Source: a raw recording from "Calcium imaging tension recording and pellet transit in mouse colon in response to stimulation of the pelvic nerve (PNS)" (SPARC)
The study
Excised colons from adult male and female mice, gently flushed and perfused with oxygenated Krebs-Ringer's at 35 degrees, are studied by calcium imaging, tension recording and pellet transit to find how pelvic nerve stimulation affects colonic motility. It is part of a larger mapping of the colonic nervous system.

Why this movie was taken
It is one recording of many, made to image the middle colon with pelvic nerve stimulation (20 Hz, 10 s); nobody selected it, so it may be uneventful. GCaMP6f is in cholinergic myenteric neurons (ChAT) and GCaMP3 is widely expressed (CAGGS), muscle included. Both are shown in the same grey, so brightness alone does not identify the cell type. Single widefield view, 20X in the file name, gamma 0.8, one contrast throughout. There are 479 frames, each the mean of 5, so fast events are blurred; they span 0 to about 120 s if 0.05 in the file name means seconds per raw frame. The scale is uncertain and the stimulus onset is not given. Movement, focus shifts and bleaching are uncorrected and can change brightness.

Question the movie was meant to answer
Do calcium signals or tissue position change during the recording, and if so where, when and in which structures?

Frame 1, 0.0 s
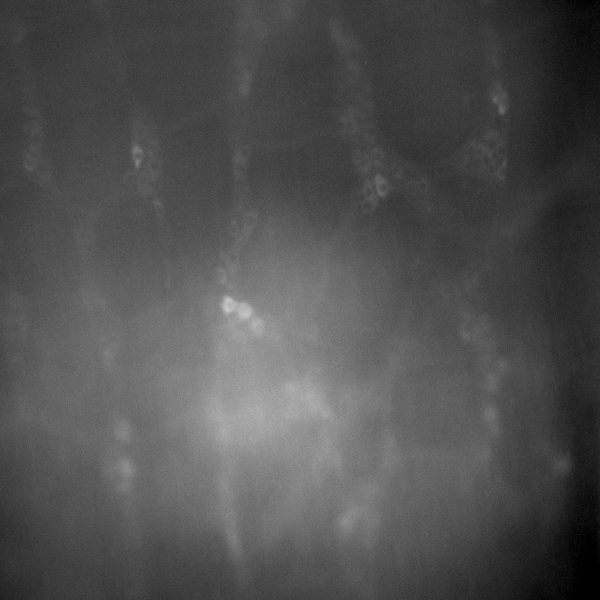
The myenteric plexus of the mid colon is in view, a network of enteric ganglia lying between the circular and longitudinal muscle layers. From other work, its sensory neurons, interneurons and motor neurons form local circuits: cholinergic motor neurons excite the muscle, while inhibitory ones relax it through nitric oxide and purines. Pelvic nerve pathways bring in parasympathetic drive, largely by nicotinic transmission onto enteric neurons. The 20 Hz train asks whether that drive recruits these neurons, and whether the muscle then contracts or moves the tissue.

The ganglia run as roughly parallel, elongated chains joined by thin connecting strands. In the sharper ones, many neurons appear as rings around dark nuclei, as expected for GCaMP largely excluded from the nucleus. Scattered cells are brighter, most strikingly a row of three mid-field whose cell bodies look filled. They could hold high calcium, express more sensor or be damaged cells with sensor in the nucleus; one frame cannot separate these. The ganglia farther along are blurred under a diffuse glow, so the wall probably curves out of focus there, with muscle GCaMP3 possibly adding to the haze. This is a starting state, not proof of rest, since stimulus timing is unknown.

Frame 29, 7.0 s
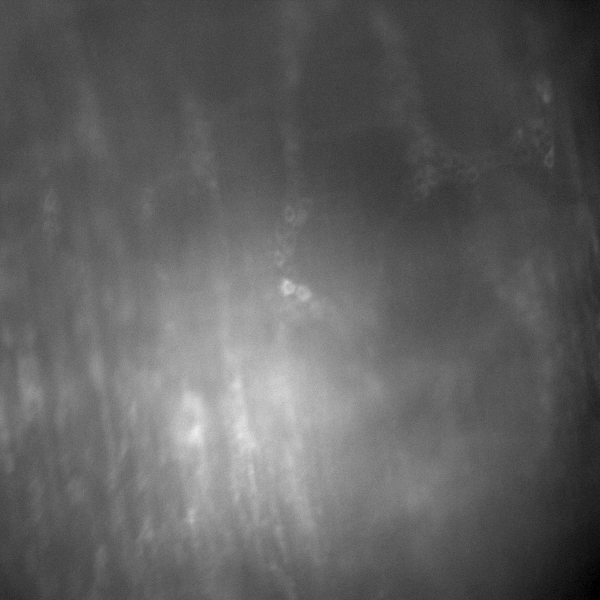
The muscle wall has become active or changed depth, and the tissue is sliding. Around 2.3 s, densely packed spindle-shaped cells and fibres appeared across the lower half, having shown first at its left edge about a second earlier. By 3.5 s only scattered cells stood out, and by 4.8 s they had vanished. Now streaks reappear, mostly on the left. They run parallel to the ganglia, which in mouse colon usually lie circumferentially, so they are probably circular muscle with interstitial cells or nerve fibres. A calcium wave in muscle could do this, but the ganglia blur as the spindles sharpen, so contraction bringing another layer into focus must contribute.

The plexus has shifted across the ganglionic rows, probably along the colon, and fastest after 5.8 s. No neuronal calcium transient separates from this movement. Two of the bright mid-field neurons sharpened into rings with dark nuclei, so their earlier filled look was probably defocus, which weakens the damaged-cell explanation.

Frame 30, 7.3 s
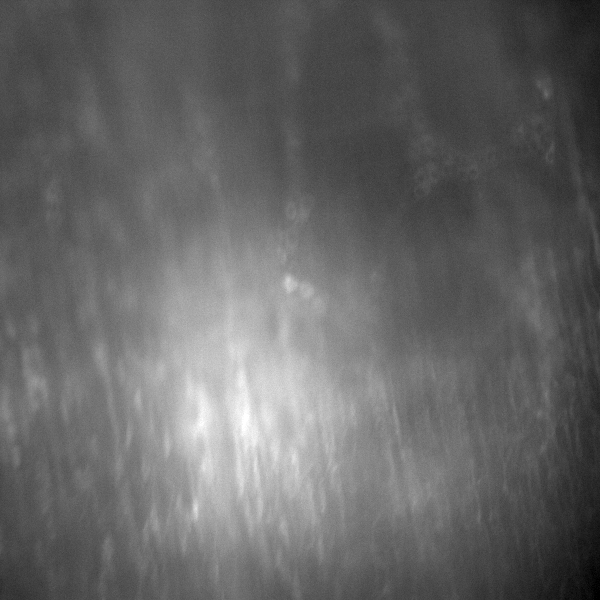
The circular muscle appears to be entering a second episode of activity, about 5 s after the first. Within one frame interval, the spindle-shaped cells spread from the left across the lower half to the far side, repeating the earlier left-first order. The diffuse glow around them also rises. Refocusing mostly redistributes light in a widefield image, so this favours a real GCaMP rise in muscle, perhaps with interstitial cells, although tissue shifting under uneven illumination could add to it.

The wall is also deforming. The lower-left cells move a little inward and along their own long axes, while the far upper-right ganglion hardly moves, so the tissue is being strained rather than simply carried along. The two bright mid-field neurons lose their ring outlines, consistent with contraction pushing the plexus out of focus; their change is not evidence of firing. A motor-neuron burst or spontaneous muscle rhythm could drive this, and without stimulus timing it cannot be attributed to the pelvic nerve.

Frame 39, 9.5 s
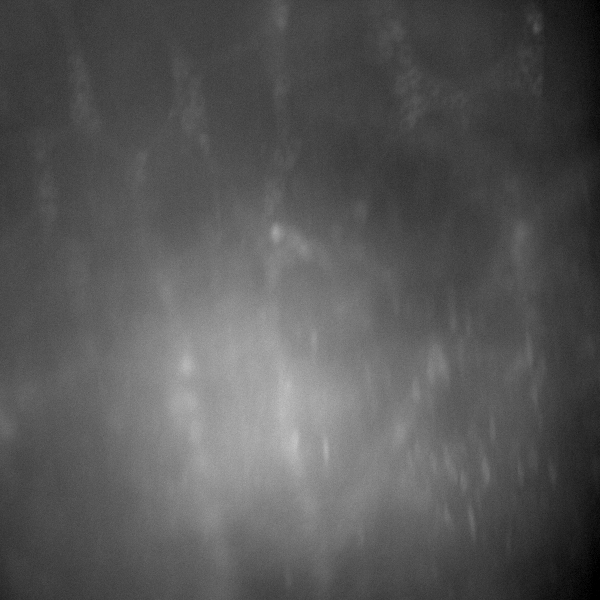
The circular muscle's second episode peaks and then subsides, leaving the wall displaced. The spindle-shaped cells are densest around 7.5-8.0 s, thin to scattered cells by 8.5 s and are mostly gone by 9.5 s, while the diffuse glow falls, repeating the first episode's course. They clear first at the left, where they appeared first, so activity may be travelling across the field, probably along the colon. Between 8.5 and 9.0 s the tissue barely moves and many cells dim beside others that stay sharp, which favours falling calcium over defocus; the blur at 9.5 s adds defocus. The last bright cells could be strongly expressing muscle or interstitial cells.

The plexus now slides along the ganglia's long axis, the direction in which circular muscle would shorten. It moves mostly before 8.5 s, farther on the right than at the far left, so the wall shears. The bright mid-field neurons then start back by 9.5 s, probably as tension eases. No separate neuronal transient is resolved.

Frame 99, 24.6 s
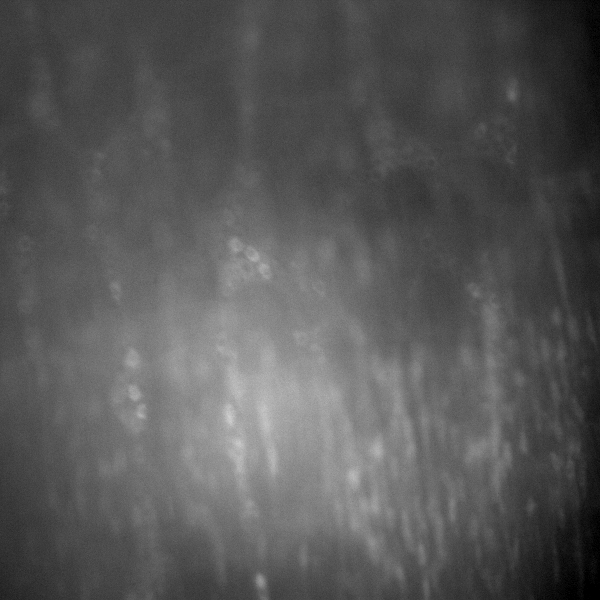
The circular muscle keeps a regular rhythm. Blurred bright streaks cross most of the field at 12.8-13.8 s, sharp spindle-shaped cells fill the lower half at 18.3-19.6 s, and streaks return at 23.6-24.6 s, so episodes have come about every 5.3 s since the start. At 13 s neurons hold their ring outlines while muscle beside them glows, and at 24.6 s they do so again, which favours a calcium rise in muscle over refocusing. In the same kind of preparation, phasic contractions at about 10 per minute accompany calcium rises in circular muscle and interstitial cells of Cajal (PMC11937701), a rate this rhythm matches.

The plexus slides back along its ganglia by about 15% of the field between 9 and 17 s, then is pulled the other way at 24 s as the muscle fires.

Two neurons probably fire while their neighbours do not. One in an upper ganglion brightens from 10.8 s, far outshines the cells around it at 12-13 s and fades by about 15 s. Another, in the small cluster below the bright row, brightens between 12.3 and 13.3 s, stays bright to 17.8 s beside an equally sharp neighbour and is faint by 24.6 s. Nothing here links either to the pelvic nerve.

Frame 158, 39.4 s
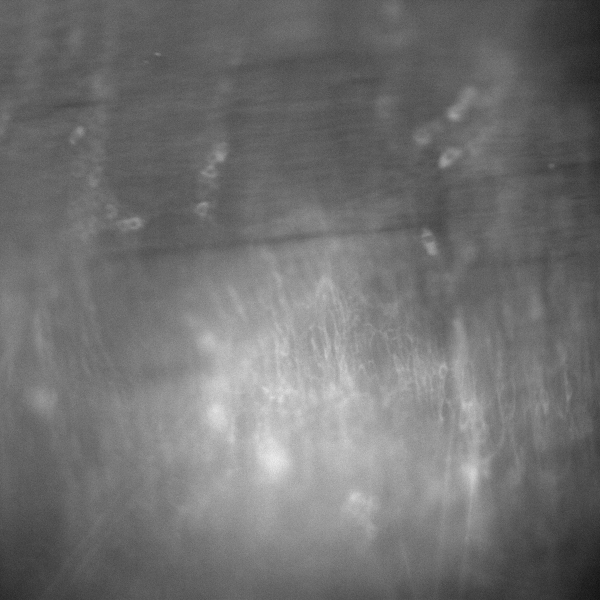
A large contraction of the neurogenic type begins. The circular muscle keeps its rhythm with an episode at 29.6 s, and the plexus lies almost still across its rows until 32.9 s. It then slides leftward across its ganglia by over two-fifths of the field, mostly before 36 s, and holds there until 39.4 s. Fine striations crossing the ganglionic axis appear as the slide starts, and dark creases follow, probably longitudinal muscle and folds of a shortened wall. Circular muscle streaks fill the lower half at 34.6-36 s, and a spindle mesh returns at 39.4 s.

From 34.4 s the diffuse glow also beats at roughly 1.5-2 Hz, close to the limit of these averaged frames. In other mouse colons, motor complexes carry rapid muscle oscillations driven by cholinergic motor neurons, which oscillate near 1.9 Hz (PMC11937701), so muscle calcium is the likely source.

Neurons join in. At 38.4-39.4 s three cells at one corner of an upper ganglion light up while rings beside them stay as they were, so this is probably firing, not refocusing.

In the published protocol for this preparation the pelvic train starts 30 s into the recording (PMC11937701). If that held here, movement began about 3 s into it, making the nerve a likely trigger, though a spontaneous contraction cannot be excluded.

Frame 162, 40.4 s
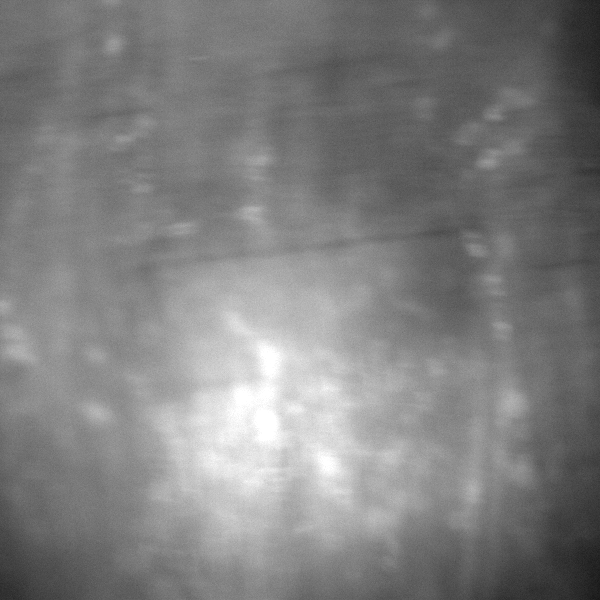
The contraction deepens: the circular muscle fires another episode while its calcium keeps climbing, and the wall, held still since about 36 s, starts to slide rightward. The sharp spindle mesh shifts away from the right and by 39.9 s is brightest toward the lower left, opposite to the tissue's motion. That could be a calcium wave running opposite to the earlier left-first order, or a focal plane sweeping through the tilted wall. The glow rises over the whole field, including ganglia far from the brightest zone, which fits a general rise in muscle calcium.

Several blurred bodies, already faintly visible, brighten intensely and stay bright at 40.4 s after the mesh has blurred. Defocus alone would not brighten them, so a calcium rise is likely, probably in ganglionic neurons with muscle adding glow; tissue entering stronger illumination could contribute. Neurons beyond the crease also stand out more than they did before the contraction, so recruitment is not confined to this patch.

The plexus slides across its ganglia, probably along the colon, accelerating after 39.9 s. Longitudinal muscle shortening or pull from neighbouring colon could drive this.

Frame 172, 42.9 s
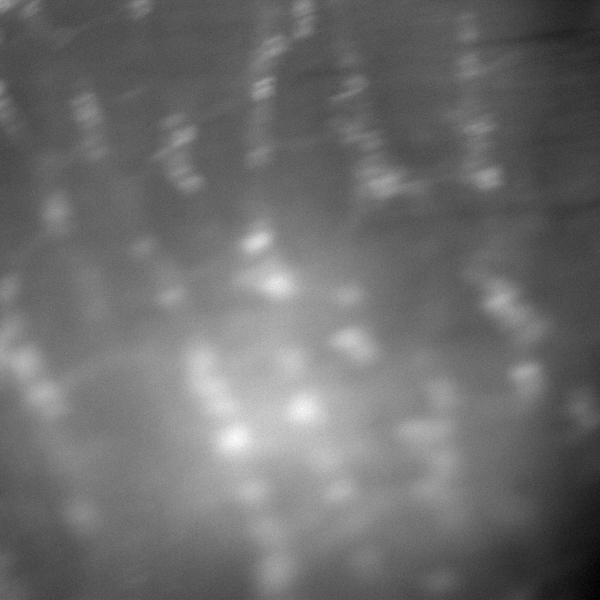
Neurons throughout the plexus are now lit, as the colon keeps sliding. Chains well outside the central glow shine as bright bodies, and an upper ganglion that was faint before the contraction stands out more than twice as strongly at 42.9 s even though it is blurred. Defocus would lower that contrast, so a widespread calcium rise in cholinergic neurons is likely; cells crossing the brighter central zone gain further, so uneven illumination adds to their glow. In the same kind of preparation, about 60% of cholinergic neurons respond early or midway through a neurogenic contraction (PMC11937701).

The muscle glow beats strongly and in step across the field from 40.4 to about 42 s, then falls as the spindle mesh disappears, as after earlier episodes.

The plexus crosses about two-fifths of the field at fairly steady speed, then also drifts along its ganglia, fastest after 42.4 s. Neighbouring neurons keep nearly the same spacing, so this patch is mostly carried as a unit, and pull from colon elsewhere fits better than strong local longitudinal shortening. The main crease travels with the tissue and fades by 42.9 s, through unfolding or defocus.

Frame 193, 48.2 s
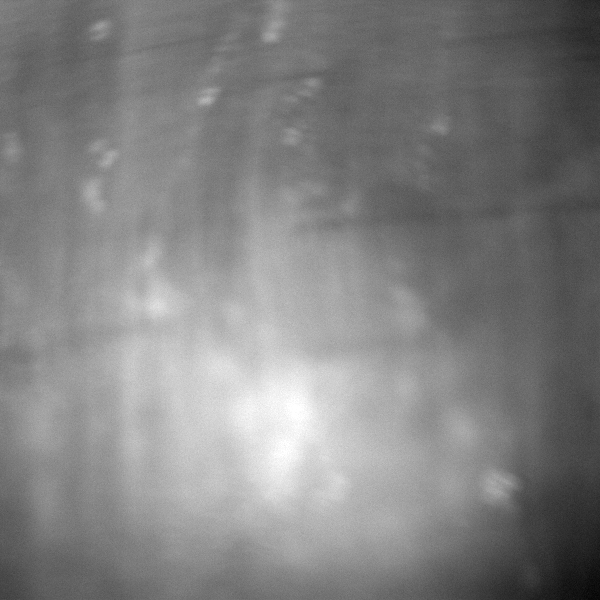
Neuronal recruitment peaks as the circular muscle fires another left-first episode and the sliding colon reverses. At 44.4-44.9 s ring-shaped neurons are sharp and bright in every upper ganglion, with about four times their contrast before the contraction. Rings just as sharp were faint then, so focus alone cannot account for it; most cells in the ganglia, rather than one or two, have probably raised their calcium. By 47-48 s the contrast has halved, partly through blur and haze.

Spindle-shaped cells emerge on the left at 43.7 s, spread across to the far side by 44.7 s and vanish by 45.7 s, about 5 s after the 39.4-39.9 s episode, so the slow rhythm survives the contraction. The faster beating is weak here, and when it grows again after 45.5 s separate regions often beat out of step, as patches of muscle could but a lamp could not.

The plexus keeps its rightward course until about 44.5 s, then slides back, passing its 42.9 s position. Creases reappear during the return, fitting renewed circumferential shortening or slack. At 48.2 s haze rises with broad blurred bands parallel to the ganglia, probably circular muscle approaching its next episode.

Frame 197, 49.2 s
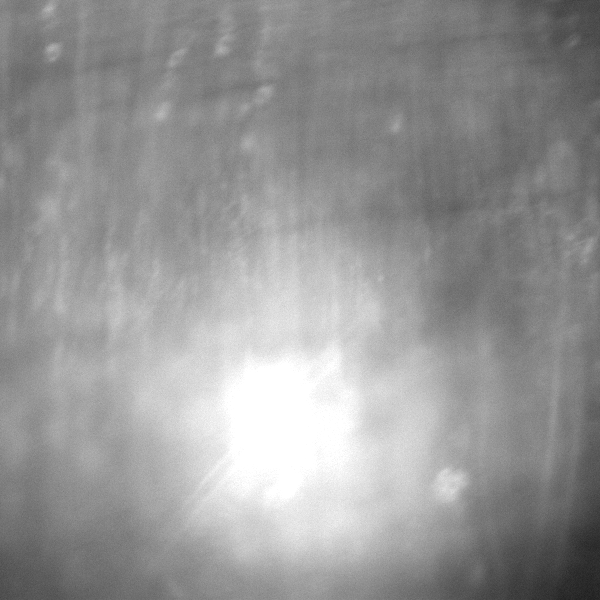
The circular muscle enters its next episode about 5 s after the last, now with the sharpest local brightening so far. Spindle-shaped cells and fibres emerge on both sides by 49.0 s and fill much of the middle by 49.2 s, so the earlier left-first order is not evident.

A pair of thin, straight fibres oblique to the ganglia sharpens at 49.0 s, probably a nerve bundle or a small vessel, showing that depth is changing. By the next sample, a patch several neurons wide saturates, hiding part of the pair while its lower end stays visible and the glow spreads. Refocusing alone should not add so much light, so a rapid calcium rise in an out-of-focus ganglion or muscle is plausible. But the bright zone stays nearly fixed while the tissue slides, so uneven illumination or bright tissue entering it could contribute, and saturation hides the source.

The plexus keeps sliding back across its rows, slowing slightly. Pelvic-nerve drive remains unproven.

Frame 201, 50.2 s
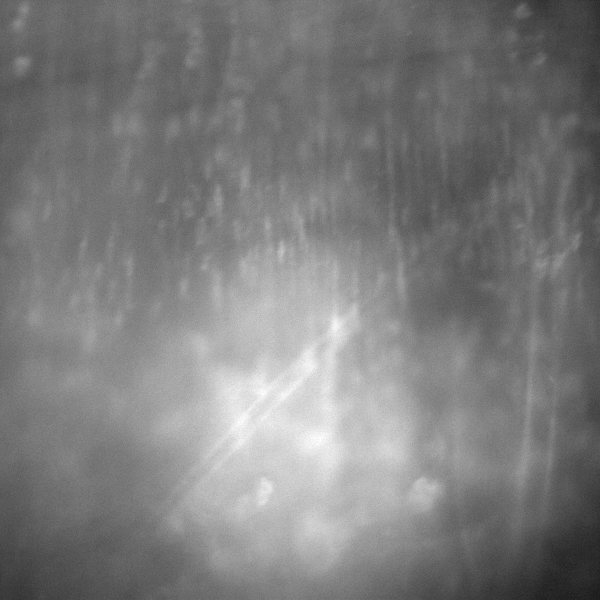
The contraction's fast muscle oscillation explains the intense flash at 49.2 s. The patch drops below saturation by 49.5 s, saturates again at 49.7 s and falls once more by 50.0 s, while tissue across the whole field brightens and dims in step, by roughly 10-15%. The diffuse glow beats but the outlines of neurons do not brighten with it, whereas a lamp or exposure change would scale both. A field-wide calcium oscillation near 2 Hz in muscle is therefore likely, though one value per quarter second barely resolves it. In other mouse colons such rapid oscillations ride on the slow depolarisation of a motor complex and depend on cholinergic motor neurons (PMC11937701). Saturation hides which cells within the patch contribute.

The slow episode continues beneath it. Spindle-shaped cells stay distinct in the dimmer samples and become crisper across the middle by 50.2 s; neurons beyond them lose their ring outlines, so changing depth contributes.

The plexus keeps sliding back at a steady pace across its rows, with a smaller shift along the ganglia. The paired oblique fibres sharpen along their length and meet another strand; they could be vessel walls or nerve bundles.

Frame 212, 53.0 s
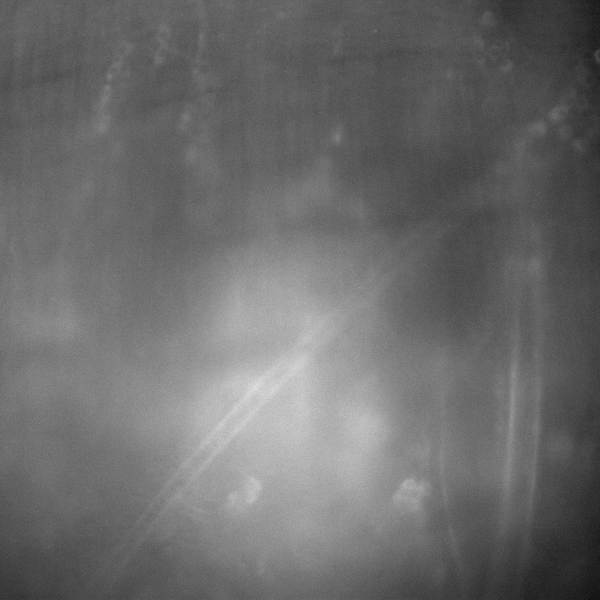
The circular muscle's episode is ending, and the sliding colon is coming to rest. Spindle-shaped cells thin out by 50.7 s, a few short, sharp ones persist at 51.2 s, and nearly all have gone by 51.7 s, as in earlier episodes. The glow also falls, which fits declining muscle calcium, but it stays well above its level before the contraction and keeps beating in step across the field. The neurogenic drive to the muscle therefore probably outlasts each slow episode. Ring-shaped neurons sharpen in the ganglia at the same time, so the focus is also shifting from muscle to plexus; they no longer shine as they did at 44.4 s, so their strong recruitment has largely passed.

The plexus moves mostly before 51.7 s, then almost stops. Upper ganglia travel about twice as far as the two lower cell clusters, which even edge back by 53.0 s, so wall regions or layers are shearing, probably as tension eases.

The strand I described as meeting the paired oblique fibres fades with the spindle cells, while the pair continues past that point toward a ganglion. It was probably an overlying active muscle or interstitial cell, not a branch. The pair may be an internodal nerve bundle or a vessel.

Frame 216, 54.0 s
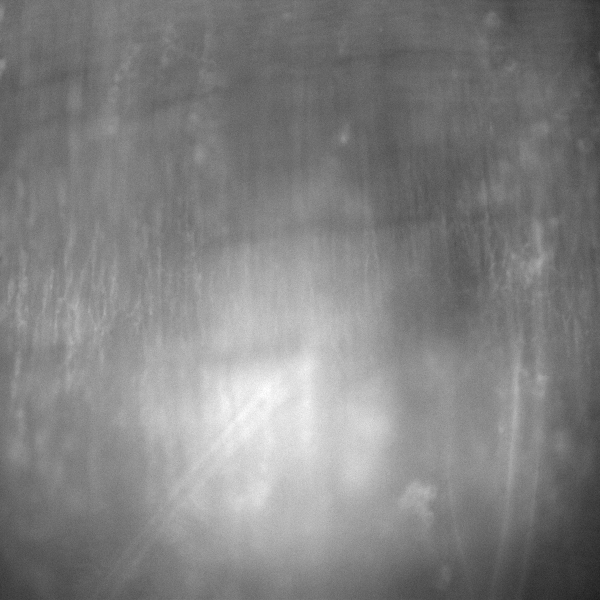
The circular muscle begins its next episode while the plexus is still almost at rest, again about 5 s after the last. Spindle-shaped cells are faint at the left by 53.2 s, distinct by 53.5 s and spread inward by 53.7 s, when others emerge beside the far-right ganglion; by 54.0 s fine streaks also cross the middle. This restores the left-first order, but the right shows before the hazy middle, so a simple travelling wave is not established. Glow or wall tilt may hide the middle cells at first.

The first cells brighten while many neurons elsewhere stay ring-shaped and move little, which supports muscle calcium rising before substantial shortening. Then the upper-right neurons blur, the oblique pair softens from its upper end, and creases across the circular muscle's axis darken, consistent with contraction starting to fold and refocus the wall.

The central glow at 54.0 s probably includes active muscle, but the whole field still beats near 2 Hz, peaking at 53.2 s, so any single sample mixes the slow episode with the fast oscillation. No separate neuronal transient is resolved.

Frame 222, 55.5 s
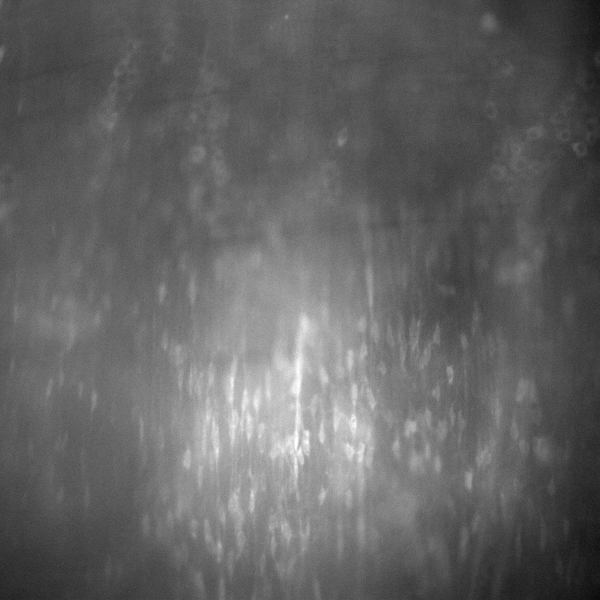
The circular muscle's episode fills the middle and then begins to clear from the left. Fine streaks sharpen centrally by 54.2 s, the cells are packed and partly saturated at 54.7 s, and the left-hand cells have thinned by 55.0 s while those in the middle and right stay distinct. That repeats the earlier left-first clearing. The 54.7 s peak also coincides with a crest of the faster field-wide oscillation, so slow episode and fast beat add together there.

Changing depth now shapes much of the pattern. Spindle cells shift toward the lower half as upper-right neurons regain ring outlines and the oblique pair disappears by 54.5 s, as expected if the focal plane sweeps a tilted or bending wall. Upper neurons barely move sideways, and the creases soften, so this patch is probably unfolding. The remaining short, plump cells could be muscle or interstitial cells with lingering calcium.

A straight fibre parallel to the muscle sharpens from a streak already blurred at 54.0 s; it is probably a nerve bundle or vessel refocusing, not firing. No neuronal transient is resolved.

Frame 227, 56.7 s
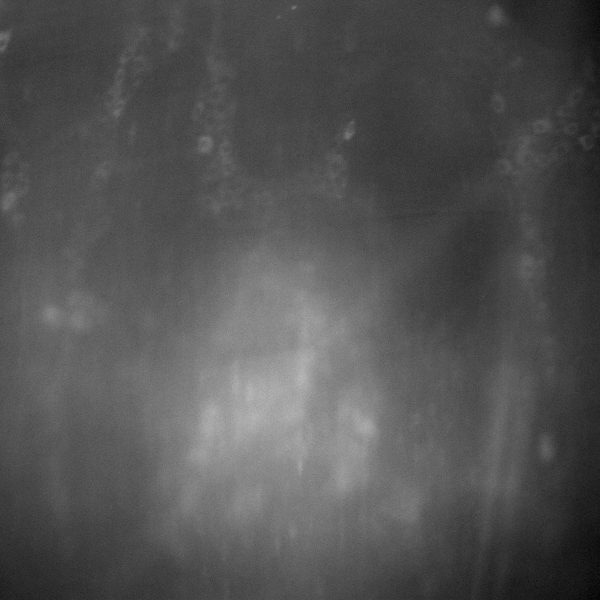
The circular muscle's episode ends about 3.5 s after its first cells brightened, and the wall lengthens again as it relaxes. The remaining left-hand cells disappear first. By 56.0 s many spindle cells have faded beside the straight fibre while it stays sharp, even though a crest of the fast oscillation is brightening the whole field, so calcium in those cells is probably falling. From 56.2 s the fibre itself broadens, so defocus helps remove the last central cells by 56.7 s. The glow that had stayed high between episodes now drops to nearly its level before the contraction, and the oscillation weakens. The motor complex itself therefore seems to be ending, about 24 s after the tissue first lurched.

The upper ganglia move along their long axis away from the lower wall, mostly before 56.2 s, while a blurred cell body at the lower right hardly moves. This stretch along the circular axis fits relaxing muscle. Ring-shaped neurons then sharpen as the plexus returns to focus there, with no separate transient resolved.

My view that softening creases meant unfolding is weakened: they reappeared at 56.0 s with fine striations, probably longitudinal muscle, then faded, so changing depth partly controls their visibility.

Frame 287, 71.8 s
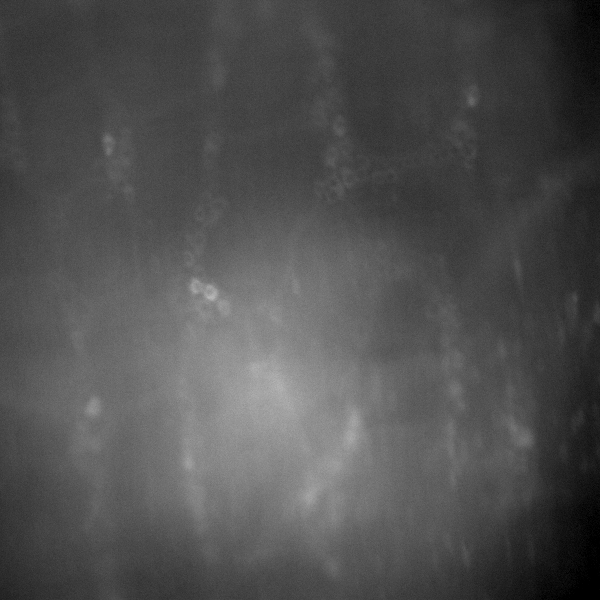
The circular muscle keeps its roughly 5-s rhythm: spindle-shaped cells are bright at 59.2, 64.3 and 69.3 s and mostly dark between. The episode from 68.7 to 71.3 s crosses the field plainly from left to right, the left clearing while the right is still lit. In the quiet samples at 66.8 and 71.8 s, a few short cells persist only at the far right. Two bright mid-field neurons give the best control so far. They stay ring-shaped at 69.3 and 71.8 s while the spindle cells beside them vanish, so muscle calcium probably fell with little local refocusing.

The colon slides rightward across its ganglia by over a fifth of the field, mostly between 59.2 and 64.3 s, then almost stops much nearer its place before the contraction. Such a slow return, after the muscle glow has fallen, fits relaxation; in other recordings a neurogenic contraction also ends this way, without always restoring the original position (PMC11937701). Within the slow rhythm, the plexus drifts one way along its ganglia during the quiet phase and back as activity crosses, from 69.3 to 70.8 s, farther on the right, as expected from shortening.

That pair may belong to the original bright row, carried back into view. No neuronal transient is resolved.

